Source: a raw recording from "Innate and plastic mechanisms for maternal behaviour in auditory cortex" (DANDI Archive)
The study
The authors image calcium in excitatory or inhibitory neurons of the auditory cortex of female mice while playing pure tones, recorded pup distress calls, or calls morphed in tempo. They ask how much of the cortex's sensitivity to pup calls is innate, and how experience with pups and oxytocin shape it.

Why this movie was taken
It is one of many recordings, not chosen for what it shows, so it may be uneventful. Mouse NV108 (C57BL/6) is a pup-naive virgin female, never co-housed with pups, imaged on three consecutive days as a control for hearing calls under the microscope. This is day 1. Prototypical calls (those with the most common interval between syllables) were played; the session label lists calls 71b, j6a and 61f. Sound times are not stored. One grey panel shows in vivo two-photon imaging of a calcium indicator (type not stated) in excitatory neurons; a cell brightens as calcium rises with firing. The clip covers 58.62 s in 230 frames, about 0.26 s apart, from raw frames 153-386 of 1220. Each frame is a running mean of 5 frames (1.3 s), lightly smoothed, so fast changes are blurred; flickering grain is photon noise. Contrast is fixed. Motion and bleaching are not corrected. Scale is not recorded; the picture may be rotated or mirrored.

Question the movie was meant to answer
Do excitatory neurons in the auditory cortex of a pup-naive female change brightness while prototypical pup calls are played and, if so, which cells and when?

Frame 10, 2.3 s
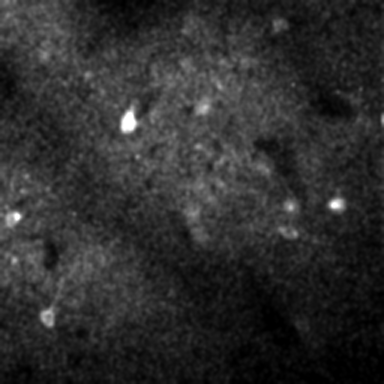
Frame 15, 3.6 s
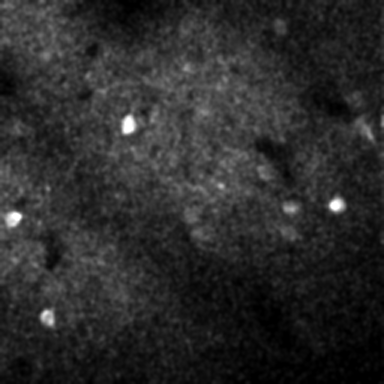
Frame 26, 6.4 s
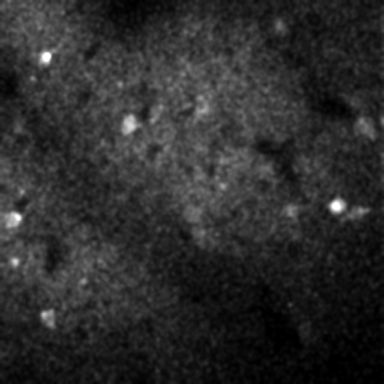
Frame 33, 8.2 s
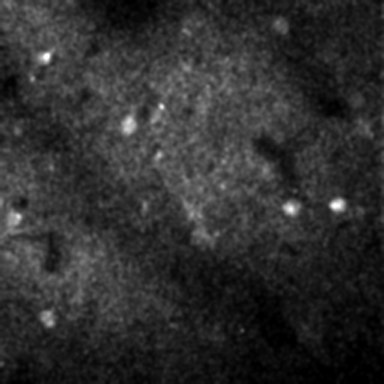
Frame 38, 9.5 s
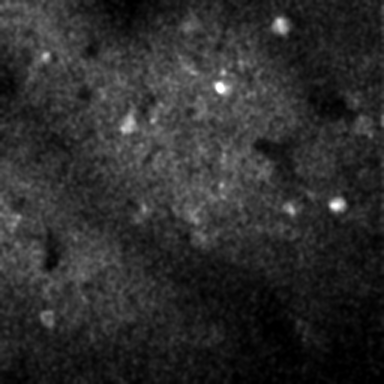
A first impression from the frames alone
The volleys near 23 and 54 s recruit the same cells, while the volley near 3 s recruits a different mix; three calls in rotation would predict this. Seen: near 3 s the brightest left-edge cell is the upper one. Near 23 and 54 s that cell barely responds and a compact structure below it dominates. A small spot at the upper-left border and a faint lower-right soma also appear at 23-25 and 53-55 s but are not evident at 2.3-3.6 s. The upper left-edge cell glows weakly again near 35 s. Inference: the notes propose presentations about 10.2 s apart, and the session lists three calls. In a fixed rotation, 22.5 and 53 s would be the same call, and 2 and 33 s another. The shared core plus call-specific members would then be a simple population code for call identity in a pup-naive female. The order of calls is unknown, so adaptation or spontaneous variation remain alternatives.

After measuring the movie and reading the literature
Same few cells fire together 31 seconds apart
In the hearing cortex of a mouse that had never met pups, the same three bright structures lit up together twice about 31 seconds apart while a different one led an earlier burst, but one clip without sound times cannot show that they identify a particular pup call.

Untested first: the sound log, call order and other 986 raw frames are not available, so no statement about call identity can be tested directly.

What is seen. In one mouse and one clip, two volleys near 22.5 and 53 s are the most alike pair of moments (r=0.78; 99th percentile 0.42). Three of four structures above threshold in the first are also above threshold in the second: a compact left-edge structure, a border spot and an elongated cell. The volley near 2-3 s is led by another left-edge cell (z10.3 against 1.4 and 0.6) and shares the elongated cell. Of six named structures, four take part in all three volleys with changed weights. The border spot is present near 3 s, contrary to the first reader. Against the contrast: its bootstrap interval includes zero, and it vanishes outside the named cells. Motion does not make it; registration changes nothing. The running mean cannot create a recurrence 31 s later, but the short excerpt can make a chance pair look special.

Why. The volleys begin near raw frames 160, 240 and 360. The same 40-frame phase is nearly best in two other mice, and tones show that frame number can carry a sound clock. I infer call responses on a 10.24 s schedule, at about even odds. Against: two other clips of this mouse show no lock, the four held-out movies together give only p=0.09, and 7 of 10 population events in the main movie are off the grid.

Does it encode which call? Strict rotation predicts that slots 240 and 360 match, which holds, and that 160 and 280 match, which fails in this movie: nothing happens near 32-33 s. Lag three is not reliably favoured here (p=0.13). It is favoured when movies are pooled (p=0.013; held-out p=0.0165), which supports rotation, though one contributor probably had five stimuli. In mouse NV84, slots three apart match best, but slot 240 shares cells with both. A shared call-responsive set with variable weights needs less. Another pair of cells recurs at 30, 38.5 and 49 s off this grid, so recurrence alone does not show sound drive.

Literature. The source paper could not be opened; its record makes call responses in naive females its topic. The nearest opened paper states that repeats of a sound recruit differing ensembles; another found similar responses across pup calls. What is new is one instance.

Verdict. Recurrence of three structures in two volleys: real. Sound drive: plausible, not established. Call identity: cannot tell. Similarity at one, two and three slots over all 1220 frames would decide it.

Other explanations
1. Call-specific response, strict rotation of three calls (first reader), about 0.15. For: 240-360 best in main; 160-280 best in other2 (r=0.83); lag-three similarity exceeds other lags on the grid across 5 call movies (p=0.013) and across the 4 held-out ones (p=0.0165), positive in 4 of 5. That last result goes against my reading. Limits: one positive movie (other4) plays tempo-morphed calls in what its length suggests is a five-stimulus design, where lag three is not predicted, and few pairs enter per movie. Against: main slots 160-280 should match but no volley occurs at 280 (upper left-edge z0.2, lower-left soma z0.3, r=0.27) and 200-320 gives r=-0.08; lag-three excess in main p=0.13. The 35.3 s glow is about 3 s after the slot. In other2, slot 240, a different call under rotation, matches 160 and 280.

2. Call-specific response in an unknown order, about 0.14. For: the swap between upper left-edge and compact structures. Against: one presentation of the supposed other call; untestable.

3. Spontaneous assembly recurrence, about 0.20. For: another pair, at (151,75) and (243,225), recurs together at about 30, 38.5 and 49 s; frames 300 and 343 match at r=0.66; the volley cells fire again off-grid near 6 and 26.5 s; most population events are off-grid; held-out phase p=0.09. Against: phase agreement of three movies.

4. Motion, focus, splice or averaging artefact, about 0.01: see registration result. The 5-frame mean blurs onset by about 0.5 s but cannot create a second event 31 s later or swap cells 44 px apart. Excerpting 234 of 1220 frames does limit us to six slots and can make a chance pair look special.

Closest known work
Nearest opened: PMC12685297 (passages). States that repeats of one sound in auditory cortex activate differing ensembles with high trial-to-trial variability. Same: changing membership. Differs: tones and holographic stimulation, not pup calls. What is left as new: only this instance in a naive female's pup-call movie.
- PMC5830453 (passages opened): neurons responded similarly to all pup calls, low selectivity among USVs in tagged cells. Speaks against a strong identity code. Differs: electrophysiology, that comparison in mothers.
- PMC11538960 (passages opened): two-photon L2/3 USV responses, no syllable preference. Differs: young anaesthetised animals, male calls.
- PMC8387235 (passages opened): virgin auditory cortex and pup calls; no single-cell identity code in passages read.
- PMC4697675 (abstract only): a model of local populations with a few discrete response states.
- PMC7677212 (source, not opened).

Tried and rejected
- Onset-score fold at 40 frames: not significant in any movie (main R=0.036, p=0.94), but also failed on tones, so not a usable negative.
- Tissue-onset fold: main peaks at 20.0 frames, not 40; a 20-frame call schedule is not excluded.
- Mean similarity on the 20-frame grid for tones: failed (p=0.48); the tone lag pattern (positive at 20, 40, 60, negative at 30, 50) worked.
- Windows: r(240,360) is 0.66-0.76 for 2-8, 2-14, 4-10 frames, 0.27 for 1-5.
- Registration: no change.

